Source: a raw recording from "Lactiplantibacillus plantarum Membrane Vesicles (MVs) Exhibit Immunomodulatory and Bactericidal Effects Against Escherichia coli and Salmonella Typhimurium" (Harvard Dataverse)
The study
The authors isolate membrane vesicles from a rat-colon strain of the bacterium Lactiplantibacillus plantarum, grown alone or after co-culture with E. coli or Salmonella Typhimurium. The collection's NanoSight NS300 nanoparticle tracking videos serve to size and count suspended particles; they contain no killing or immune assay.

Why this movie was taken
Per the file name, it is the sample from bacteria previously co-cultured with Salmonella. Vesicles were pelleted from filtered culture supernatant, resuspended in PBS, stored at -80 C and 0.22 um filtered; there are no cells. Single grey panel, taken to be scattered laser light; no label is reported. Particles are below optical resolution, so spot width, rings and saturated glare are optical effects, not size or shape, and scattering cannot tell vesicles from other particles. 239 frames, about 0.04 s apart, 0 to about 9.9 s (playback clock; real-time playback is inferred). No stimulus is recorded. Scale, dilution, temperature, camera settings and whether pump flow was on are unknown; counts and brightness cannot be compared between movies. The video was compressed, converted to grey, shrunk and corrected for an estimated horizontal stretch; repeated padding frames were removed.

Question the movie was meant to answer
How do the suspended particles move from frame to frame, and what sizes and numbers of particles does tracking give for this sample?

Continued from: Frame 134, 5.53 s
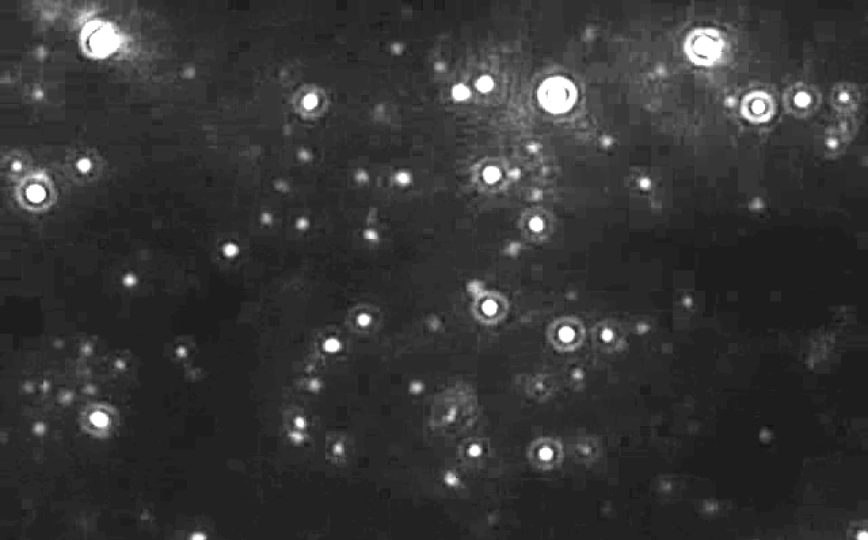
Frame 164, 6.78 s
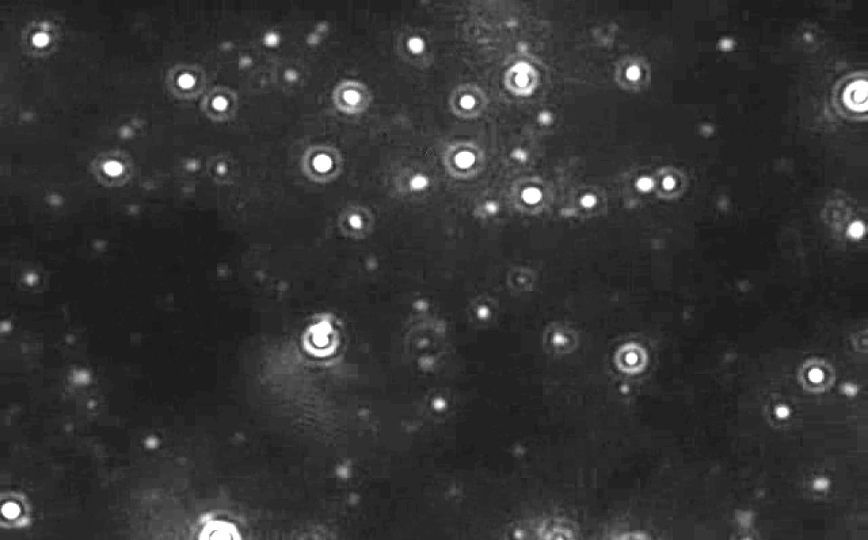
The particle that dominates the upper cluster goes on flaring as the flow carries it out. It floods its surroundings at 5.57 to 5.61 s, at 5.82 s and again, hugely, at 6.03 s, each time subsiding within a frame or two to one saturated scatterer on the same steady path with no debris. Counting back, one particle has flared repeatedly since 4.24 s, at irregular gaps of about 0.2 to 0.3 s, so it is durable and uneven, probably an aggregate. It has left the view by about 6.4 s, while others enter and renew the counted sample.

Over this longer stretch the differences in travel accumulate. The fastest tracked particles advance about twice as fast as the slowest, more than Brownian motion alone would usually give in a second, so flow that differs with depth probably contributes and one drift correction would bias sizing.

A pair entering beside a diffuse ringed scatterer seems to form a cluster by 5.95 s, then widens steadily. It was crowding in projection, not lasting attachment; if this was my unproven doublet near the lower edge, binding is now unlikely. A nearby particle goes from faint at 5.53 s to saturated by 5.95 s, is ordinary and lobed at 6.57 s, then saturated again, still a candidate tumbling aggregate.

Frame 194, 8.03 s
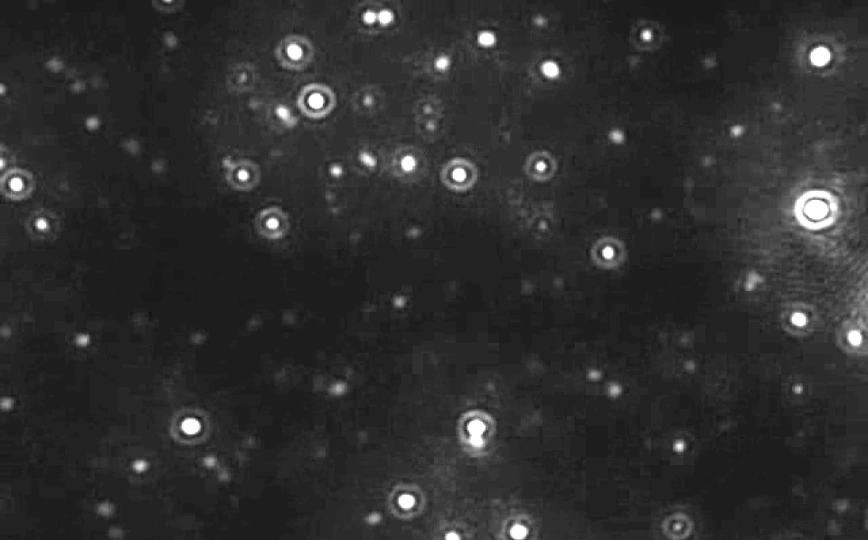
The shared flow keeps carrying the suspension along, and it now offers a better candidate for a bound pair. Near the lower edge, two touching scatterers travel together from about 7.40 to 8.03 s, while their joining axis turns smoothly from nearly level through oblique to steep, about 5 degrees per frame. Their projected spacing shrinks by only a fifth up to 7.78 s and jitters from frame to frame about half as much as two free particles would. Brownian rotation of a micrometre-scale aggregate typically takes tenths of a second, so this pace is plausible, but two particles sliding past each other remain possible.

Another strong scatterer goes from saturated to nearly invisible at 7.24 s, shows two faint lobes by 7.40 s, and fades again until 7.70 s. It then shines as a ringed compact spot, saturates at 7.90 s, almost vanishes one frame later, and is back by 8.03 s, all on one steady path. Its material evidently persists, which fits an uneven particle turning.

Two central neighbours keep a similar spacing for a while and then draw apart, so they were probably never attached. One of them fades by 7.82 s and rebrightens by 8.03 s, which again could break a track. No particle visibly bursts or fuses.

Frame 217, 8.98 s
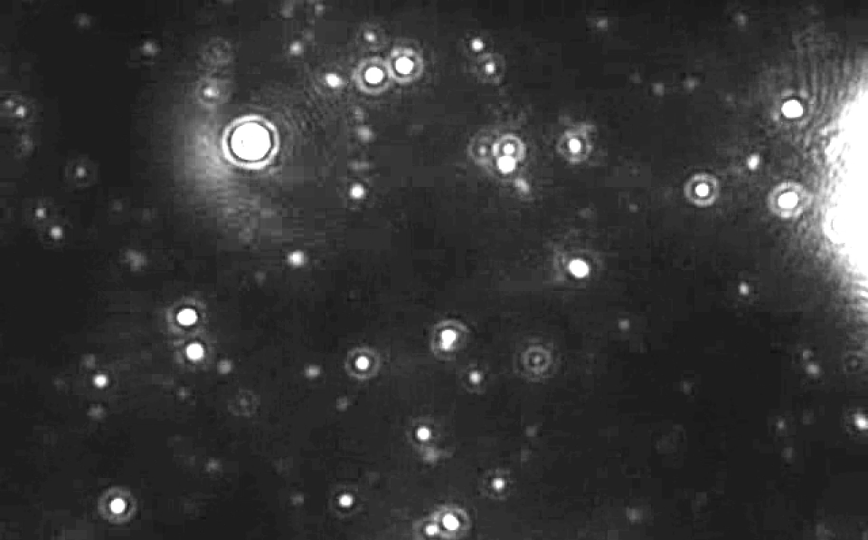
A very strongly scattering object has reached the edge of the imaged region, riding the shared flow. Light leaking in beside the rightmost particles rises unevenly from about 8.36 s, bursts briefly near 8.57 s, weakens, then becomes an enormous glare at 8.98 s. The drift runs mainly along this edge and only slightly inward, so the object is probably being carried past the view more than into it. A large aggregate turning as it approaches the beam's imaged region would explain the changes, but its source is still hidden. The particles just in front of the glare continue along the same drift, so it disturbs their detection rather than their motion.

The candidate bound pair is strengthened. It stays one unit for another 0.95 s, flaring, showing lobes and changing axis as it travels. A faint ringed neighbour saturates at 8.65 s and is faint again by 8.82 s, while the pair remains beside it.

Elsewhere, the strong scatterer that had vanished and returned keeps flickering: it is saturated from 8.19 to 8.28 s, dips, saturates near 8.50, 8.65 and 8.82 s, and between these dims to an ordinary, lobed spot, before a haloed flare at 8.98 s. Its brightness never settles, so size still cannot be read from a single frame.

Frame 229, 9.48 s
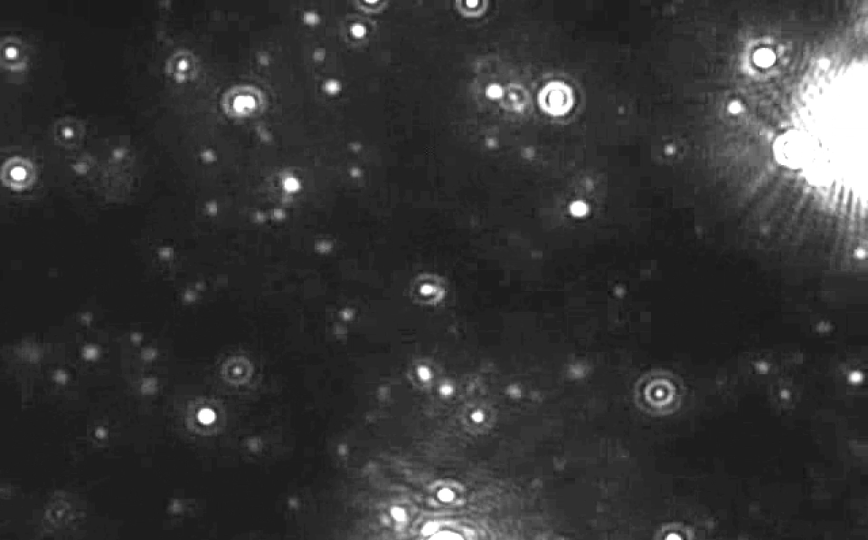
The strongly scattering object at the right edge is riding the shared flow, and its glare moves along that edge with the neighbouring particles, without clearly advancing inward. It is therefore being carried past the view rather than into it. The glare splits near 9.15 and 9.40 s, perhaps from several sources or interference, and the source stays hidden.

The large saturated particle on the opposite side, the one whose flicker I have been following, loses its halo between 9.19 and 9.23 s and is then a much weaker, lobed scatterer. No debris spreads, so a turning aggregate again fits better than rupture. The lobed unit near the centre, my candidate bound pair, almost vanishes at 9.32 s and returns by 9.40 s on the same path, as one uneven body could.

Near the lower edge, by contrast, another close pair's spacing roughly doubles, so it is probably unbound. A ringed particle flares at 9.07 s and fades, travelling only about half as far as a compact neighbour by 9.40 s, through Brownian motion, depth-dependent flow or both.

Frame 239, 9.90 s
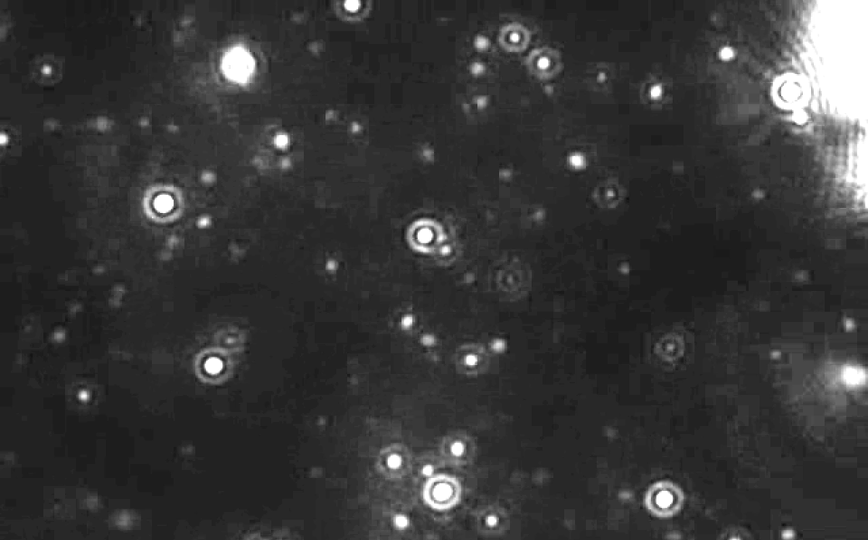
The suspension ends as it began, carried by one flow while its particles separate and flicker individually. The lobed scatterer far from the edge glare, probably the one that lost its halo earlier, flares at 9.61 s, weakens by 9.69 s, floods its surroundings at 9.78 s and shrinks again by 9.90 s. It stays on one path without shedding debris, as a tumbling aggregate would. By contrast, a faint particle nearby becomes strong by 9.57 s and stays so, perhaps through a lasting change in depth.

The lobed central unit resolves into a strong scatterer and a weaker companion, whose spacing barely changes from 9.69 to 9.90 s. Binding remains plausible but unproven. Just below, two neighbours merge in projection by 9.57 s and separate by 9.90 s, probably crossing at different depths. At the edge, a ringed particle separates from the glare, so it is not the main source.

Unequal travel, up to about 1.5-fold, persists. The drift and Brownian steps are visible, but particle sizes and concentration need calibrated tracking, and vesicle identity needs other evidence.

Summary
Bacteria release membrane vesicles that, once isolated, persist without their cells. Here particles presumed to include vesicles from Lactiplantibacillus plantarum move only passively: fluid carries them together while water molecules push each one on its own random walk. From 0 to 9.90 s the shared drift continually replaced the particles in view. With that drift removed, the spread of steps grew in proportion to time, equally in both directions for about 0.2 s, as Brownian motion predicts. Over 0.5 to 1 s it grew faster along the flow than across it, so flow that differs with depth adds to the separation.

Strong scatterers flickered from the first second, often dimming or flaring within 0.04 to 0.08 s while typical particles did not change together. One particle in the upper cluster probably produced all the great bursts, at 4.24, 4.41, 4.66, 4.95, 5.20, 5.45, 5.57–5.61, 5.82 and 6.03 s, and stayed on one path without spreading debris. Turning of an uneven particle, perhaps an aggregate, is my favoured explanation, with interference or depth contributing. Momentary brightness did not hold up as a sign of size, although the particles that are brightest on average random-walk about 20 to 40% less strongly, as somewhat larger particles would. I saw no clear bursting or fusion.

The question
The movie answers this partly. Motion is clear: particles share one drift, and each random step is about as long as a drift step. Speeds along the flow differ up to about twofold (5.53–6.78 s), and neighbours change spacing (0.2, 4.08 and 4.99 s). The independent component is Brownian over short times, with differential flow mixed in later. Absolute sizes and concentration are not answered: they need a spatial scale, temperature, viscosity, drift-corrected tracks, lit volume and dilution. Several dozen scatterers are visible at once, but that is not a concentration. Flicker hides particles (4.95–5.12 s) and edge glare covers others (8.98–9.90 s), so single-frame counts are unreliable. Nothing here identifies the particles as vesicles or shows an effect of Salmonella co-culture.

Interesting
First, some scatterers flare repeatedly while neighbours stay steadier (1.21, 3.70–4.08, 4.24–6.03 s). A smooth, round vesicle should scatter almost equally at any orientation, so these may be vesicle clumps, wall fragments or protein aggregates. Brightness can collapse in one frame while a visible axis turns only a few degrees per frame (7.40–7.78 s), so interference between parts of one body may matter more than whole turns. I am moderately confident of unevenness, not of identity. Depolarised scattering and cryo-electron microscopy could test it.

Second, three lobed scatterers each stay together for seconds: one from about 1.2 s to 5.8 s, one from about 5.7 s to the end, and a pair from about 7.4 s to the end whose spacing jitters less than that of free neighbours. Vesicles of another L. plantarum strain measure 50–170 nm [PMC11725429], too small to resolve as separate lobes, so these could be aggregates formed after filtration, through freezing or thawing. Confidence is moderate for lasting units and low for their origin. Compare fresh, frozen and refiltered samples, and analyse long, high-speed tracks.

Third, many close neighbours separate rather than stick, which could mean that surface charge or surface polymers keep particles dispersed. Confidence is low, since many may only overlap at different depths. Three-dimensional tracking, zeta-potential measurements and changes in salt concentration could test this, with membrane dye and detergent controls to identify vesicles.

